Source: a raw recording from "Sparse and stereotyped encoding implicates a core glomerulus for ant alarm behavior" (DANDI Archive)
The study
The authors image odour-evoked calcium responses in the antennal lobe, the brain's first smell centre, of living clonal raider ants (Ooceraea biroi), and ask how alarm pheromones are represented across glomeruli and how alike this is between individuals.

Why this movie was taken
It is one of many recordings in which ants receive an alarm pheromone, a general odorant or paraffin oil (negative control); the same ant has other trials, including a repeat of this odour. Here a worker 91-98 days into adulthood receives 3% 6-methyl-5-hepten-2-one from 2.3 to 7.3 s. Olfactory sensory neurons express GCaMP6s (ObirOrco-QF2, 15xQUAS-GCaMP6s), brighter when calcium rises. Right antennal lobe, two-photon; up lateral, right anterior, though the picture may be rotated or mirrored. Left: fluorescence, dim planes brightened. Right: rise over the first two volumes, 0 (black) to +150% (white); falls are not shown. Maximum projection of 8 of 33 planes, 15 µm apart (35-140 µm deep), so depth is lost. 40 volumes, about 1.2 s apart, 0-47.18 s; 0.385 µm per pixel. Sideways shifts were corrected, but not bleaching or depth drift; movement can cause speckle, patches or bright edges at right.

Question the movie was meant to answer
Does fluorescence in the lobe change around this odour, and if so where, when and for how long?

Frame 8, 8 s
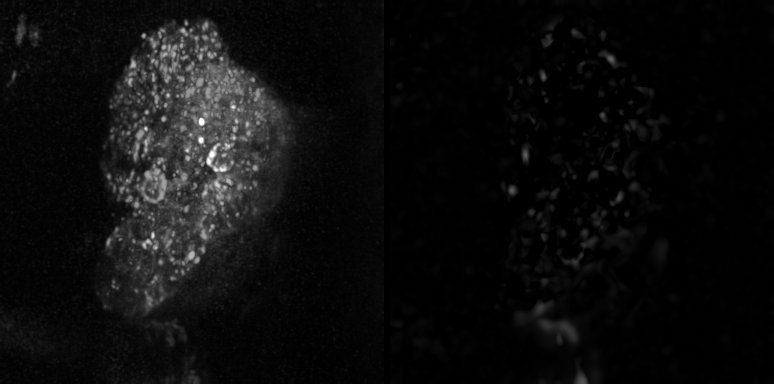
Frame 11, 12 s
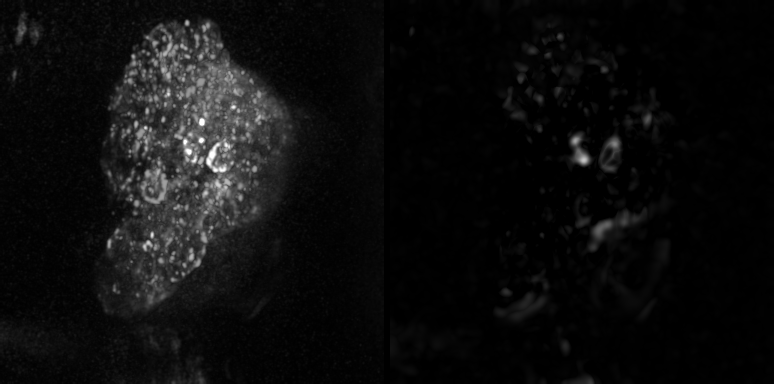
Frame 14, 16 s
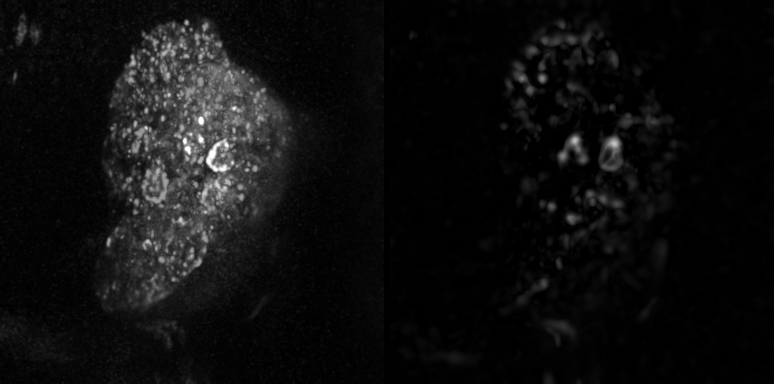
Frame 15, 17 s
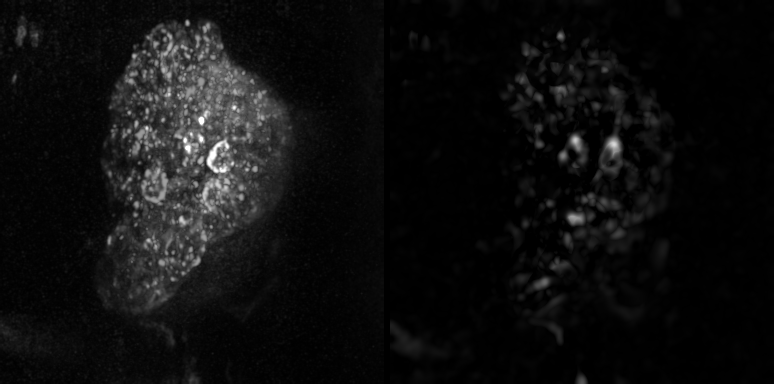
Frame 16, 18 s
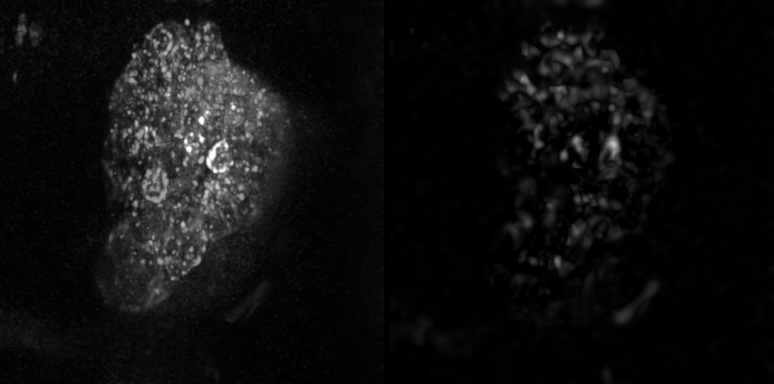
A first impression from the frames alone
Late-onset rise that forms a plateau and does not decay for nearly 40 s after the ketone. Seen: the ring is faint on the rise map at 8-10 s, clear by 12 s and still strong at 47 s, with nearly the same outline. The odour lasted only from 2.3 to 7.3 s. The rest of the map is fairly quiet at 29, 36 and 42 s, when the lobe seems close to its baseline position, yet this site stays raised, so a passing shift is a weak explanation. Established: GCaMP6s normally clears within seconds once spiking stops. Inference: the sensory terminals may still be driven (lingering ketone, persistent firing), may clear calcium very slowly, or may have changed state. A small lasting depth change at this structure remains possible. The onset, about 6 s after odour onset and after odour offset, is as unexplained as the lack of decay.

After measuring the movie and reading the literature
Slow, lasting brightening in one ant smell-centre unit
After a 5-second puff of an alarm pheromone, one ring-shaped unit in an ant's smell centre slowly brightened and stayed bright to the end of the 47-second recording, and a matching ring did so in 3 of 4 recordings with this odour (two ants of three), but no odour-free control was available and a change in focus depth is not ruled out.

Two tests the claim needs could not be run: summing the ring through all 33 planes, and odour-free (paraffin-oil) trials. The cause is therefore inferred.

Seen. Sensory axons end in glomeruli, and most odour responses there rise and fade. One bright-at-rest ring is flat during the 5 s ketone puff, begins to rise at about 8.5 s, reaches 1.3 times baseline by 16 s and stays there to 47 s while the lobe dims. None of 250 random discs matches it. The left panel clips part of the rim, but the rise map does not clip; it sags from 70% to 57%, so 'does not decay' is slightly too strong.

The late onset is ordinary: strong responses in other movies begin at 7.3-8.5 s and still hold 9% and 41% of their peak at the end. The ring is a slow, long extreme of that behaviour.

Repeats. A matching ring rises in 3 of 4 ketone movies, from 2 of 3 ants; the fourth is unclear. It rises in 0 of 2 movies with other alarm odours, where it sinks. Two positives are imperfect: the repeat's left panel comes back to 1.06-1.10, and the second ant's ring was up 7-10% from 1.2 s, before odour.

Could projection produce it? Yes, in principle: 8 planes 15 µm apart are reduced to a maximum, and the ring is only about 13 µm across, so a small depth change could bring in more wall. For this, the outline fills in (pattern correlation 0.81 across the rise, 0.98 afterwards) and neighbouring tissue drifts in step with the ring (0.89). Against it, early and late frames whose tissue matches best still differ by 22-34% in main, with medians of 1.22 and 1.29 in the other two positives; tissue correlation reaches 0.955 in the repeat. In the repeat the local drift hardly follows the ring (0.23). A control ring in each positive movie dims. Matching is never perfect, so this weakens depth change without excluding it.

I put a slow evoked response at about 55%, depth change 25%, spontaneous activity 17%, airflow 3%. Whether firing persists, odour lingers or calcium clears slowly is untested.

Nearest opened paper: PMC11265976, where another ketone's response declines more slowly in old ants. Minutes-long firing after brief odour is known in flies. New would be this odour, this ring and its near-plateau; the source paper, not readable, may already show it.

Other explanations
1. Lasting depth or tissue change moving more of the ring wall into one of 8 planes 15 µm apart: about 25%. For: outline fills in, pattern correlation drops, local drift tracks the ring in two of three positive movies. Against: matched frames still differ; the big shift at 3.6 s lowered the ring to 0.93; drift components fitted on late frames overpredict the early ring (observed/predicted 0.77-0.79; null minima 0.85-0.88 in a check, 1st percentile 0.83); same direction in 3 of 4 ketone movies.
2. Spontaneous slow fluctuation: about 17%. For: bright at rest; level also falls in 2 of 2 other-odour movies, and in rec_16003485 it was rising before odour. Against: similar onset in the three positive trials. Untested without odour-free trials.
3. Airflow or valve: about 3%; 0 of 2 other odours give a rise.
4. Clipping: rejected as cause.
5. Lingering odour is a variant of the best explanation; the neighbour decays in the same trial, which weakens it but does not exclude it.

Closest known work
Nearest: PMC11265976 (opened, passages): same species, indicator line and imaging approach. Same: glomerular OSN responses with late windows; 3-hexanone responses in PGb declined more slowly in old ants. Differs: 6-methyl-5-hepten-2-one is not in its imaging panel; no plateau in the passages read. Left as new: this odour, this ring (not identified as PGb or any named glomerulus), and a near-plateau to 47 s.
PMC4735300 (opened, passages): fly Or42b neurons fire for minutes after a 0.5 s pulse of some odours. Differs: spike recording, fast strong onset.
PMC5960692 (opened, passages): prolonged post-odour calcium in fly ORN axons. Differs: fly, shorter timescale.
PMC13733831 (abstract only; full text not archived): spontaneous OSN calcium events in O. biroi pupae. Differs: pupae, no odour.

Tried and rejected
Clipping as cause; whole-lobe brightening (lobe dims); sideways shift (under 0.3 px); chance among discs; non-specific ring brightening (control ring falls). Not rejected: depth change. My first draft said one drift component alone gave a weaker result; a check shows it does not (0.77 against null minimum 0.88). The early ring at (222,190), v4-5, coincides with a movement dip and was not used. The end of a check crashed on a noise spot; earlier output stands.

